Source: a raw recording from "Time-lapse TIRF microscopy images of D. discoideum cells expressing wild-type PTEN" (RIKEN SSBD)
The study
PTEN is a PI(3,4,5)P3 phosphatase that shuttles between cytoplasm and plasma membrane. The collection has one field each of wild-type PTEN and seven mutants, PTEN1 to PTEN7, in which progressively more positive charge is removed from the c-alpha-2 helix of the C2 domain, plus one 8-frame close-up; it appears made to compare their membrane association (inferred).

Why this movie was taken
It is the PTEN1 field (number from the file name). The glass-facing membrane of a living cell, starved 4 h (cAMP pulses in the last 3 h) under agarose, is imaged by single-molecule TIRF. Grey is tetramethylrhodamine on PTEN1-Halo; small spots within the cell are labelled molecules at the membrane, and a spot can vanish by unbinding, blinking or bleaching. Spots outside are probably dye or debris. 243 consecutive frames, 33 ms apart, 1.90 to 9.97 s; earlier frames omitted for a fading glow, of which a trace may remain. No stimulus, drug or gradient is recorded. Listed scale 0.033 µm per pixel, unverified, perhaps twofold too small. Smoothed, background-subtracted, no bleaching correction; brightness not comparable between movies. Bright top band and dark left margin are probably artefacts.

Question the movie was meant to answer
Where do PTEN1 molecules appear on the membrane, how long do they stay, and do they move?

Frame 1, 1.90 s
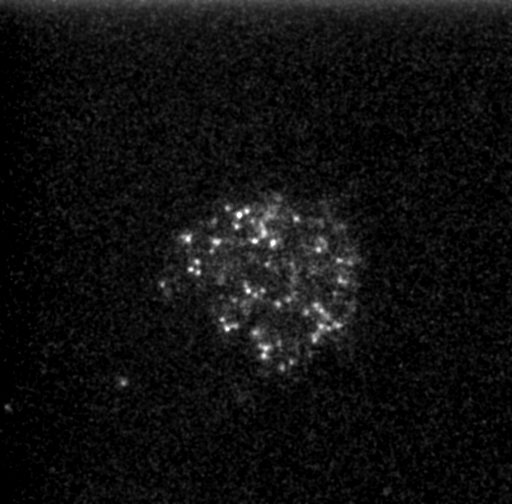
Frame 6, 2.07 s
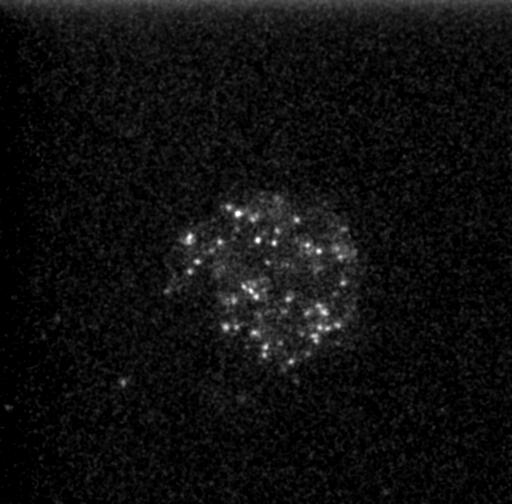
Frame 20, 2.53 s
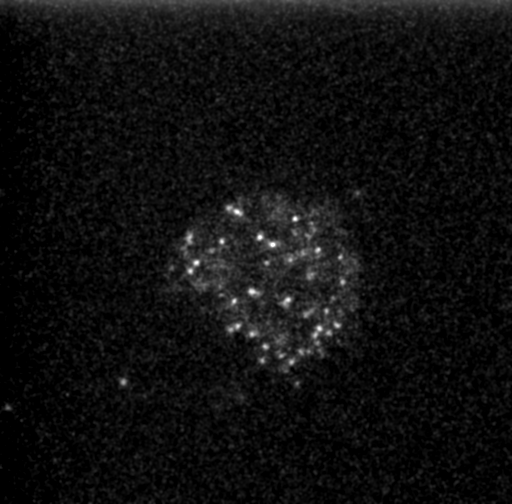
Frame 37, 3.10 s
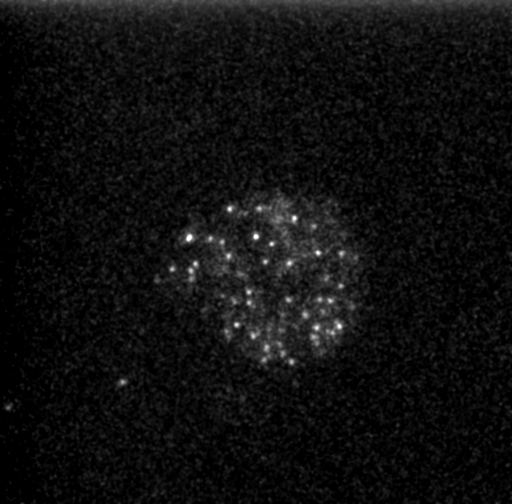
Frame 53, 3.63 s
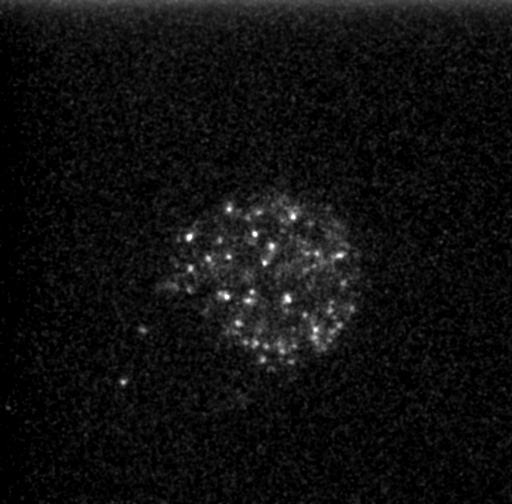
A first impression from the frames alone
A centre-left site carries PTEN1 in every contact-sheet frame for 8 s, wandering and changing brightness. Seen: each contact-sheet frame from 1.90 to 9.97 s shows a spot here. It wanders by about a spot width, brightens near 2.5, 4.6-4.9, 7.4 and 8.1 s, and doubles at times. The notes follow only pieces of it and say it fades near 5.0 s, but a dimmer spot is still there. Inference: it could be a second roughly 8 s stay like the upper-centre molecule, or a membrane patch that repeatedly captures PTEN1. The wandering argues against dye fixed on glass. The brightness episodes would then be extra molecules docking within the resolution limit. A long-lived or self-refilling site is striking for a mutant meant to hold less tightly.

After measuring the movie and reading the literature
One PTEN spot stays on membrane eight seconds
A glowing PTEN spot left of the cell's centre is present for the whole 8-second movie while drifting slowly, but six other drifting spots in the same cell last as long, and slow, long-bound PTEN molecules have been described before.

What speaks against one molecule comes first. Other spots merge with this one at about frames 12-23 and 80-92, so its identity cannot be followed through; strict linking breaks there, and its brightness is about 17% higher after the second overlap. No single-step loss was seen at this site, so the number of dyes is untested.

What is seen is clear. PTEN reaches the membrane from the cytoplasm, binds for a time and leaves. Left of the cell's centre a spot is present in 243 of 243 frames, with one dim frame, at every detection threshold tried. It wanders over about 9 px, step by small step, independently of other full-length spots; a spot on the glass outside the cell stays still. Spots scattered at random give tracks of at most 10 frames. Each frame was smoothed, with no averaging over time recorded, so processing could merge neighbours but not invent continuity.

Two sustained brightenings are real, and a second spot is resolved beside each. They do not mark a capturing site: 15 of 35 long tracks, this one included, are brightened at least as often. The rises named at 7.4 and 8.1 s last one or two frames. The levelling of its movement is not significant against free diffusion (chance 6-10%).

The site is not special. Of 49 spots present at the first frame, 8 last to the end and 7 of these are mobile. In wild type 0 of 13 spots from frame 1 last to the end, and 2 of 19 from frame 41. In PTEN2 8 of 22 do, only one mobile. None do in PTEN5 or PTEN6, but few spots are bound there, and test spots added to the PTEN5 movie were followed for only 150-180 of 235 frames. One field per construct cannot establish a charge effect.

The nearest paper opened, PMC4161299, reports that PTEN1, one histidine away from wild type, shares its slowest dissociation, and gives a slowest diffusion constant of 0.022 um2/s. Ours is 0.016 at 0.066 um per pixel but 0.004 at the listed size. Its PTEN1 rate of 0.5 per s predicts under one such spot in 49; slower rates in PMC6203803 fit better, and the difference is unexplained. The same group describes a stable state that hardly dissociates and proposes an unidentified partner (PMC3542079).

My reading (inference) is one molecule in this known state, about 70%, or a handover between such molecules, about 20%. A self-refilling patch is not needed. The observation is confirmed, the explanation ordinary, and only the description of this one track is new.

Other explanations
1. Long-lived molecules handing over at an overlap. For: two spots merge and one remains; 17% level change; strict track breaks there. Against: no decisive measurement. About 20%; same known state.
2. A patch that recaptures PTEN1. For: MSD levels off near 15 px2. Against: a free random walk with this D gives as low an MSD by chance in 10.5% (lag 60) and 5.8% (lag 80) of simulations, so confinement is not shown; no vacancies; brightening no more frequent than on other long tracks (7.1% of 5-frame means over 1.3x; 15 of 35 long tracks, itself included, do as much). About 4%.
3. Multi-dye vesicle, endosome or autofluorescent granule. For: no bleaching trend, slow movement. Against: brightness like the glass spot and other long tracks. About 5%; not directly tested.
4. Dye fixed on the glass. Against: MSD 15 px2 against 0.2. Under 1%.
5. Chance or tracker artefact. Against: random-position null of at most 10 frames, kymograph, four thresholds. Under 1%.

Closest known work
Nearest: PMC4161299 (opened in part): same constructs and probably this movie; reports a slow-dissociating, slow-diffusing state for PTEN1. Differs: population fits, and its PTEN1 k1 of 0.5 per s is faster than the survival seen here. Left as new: only this one track's description.
PMC3542079 (passages opened): PTEN-G129E has a stable state that rarely dissociates, D 0.035 um2/s; proposes an unidentified membrane partner. Differs: G129E.
PMC6203803 (passages and Table 1 opened): wild-type PTEN k1 0.11-0.22 per s, D1 0.01 um2/s (without or with LY294002 0.05 is D2, not D1). Differs: not PTEN1.
PMC7048775 (search abstract only, not opened): PI(4,5)P2 stabilises PTEN binding in vitro.

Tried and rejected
Drift or cell motion: not shared with the glass spot or other full-length tracks. Bleaching: no trend. Confinement: not significant. Extra docking at this site: the site is bright in 7.1% of 5-frame means, inside the range of 35 long tracks (median 3.3%, 75th percentile 15.5%). This replaces my earlier comparison with displaced paths, which did not use the same measure. Frame-shuffle null: uninformative, since slow spots survive it with tracks up to 243 frames. Brightenings at 7.4 and 8.1 s: not established. Image processing: each frame is smoothed by 1.2 px with no averaging over time recorded, so it can merge close neighbours but not fill gaps; no repeated frames (smallest frame difference 8.8); saturated pixels during bright episodes mean doublings are underestimated. A check failed on an import and was rerun as a check.

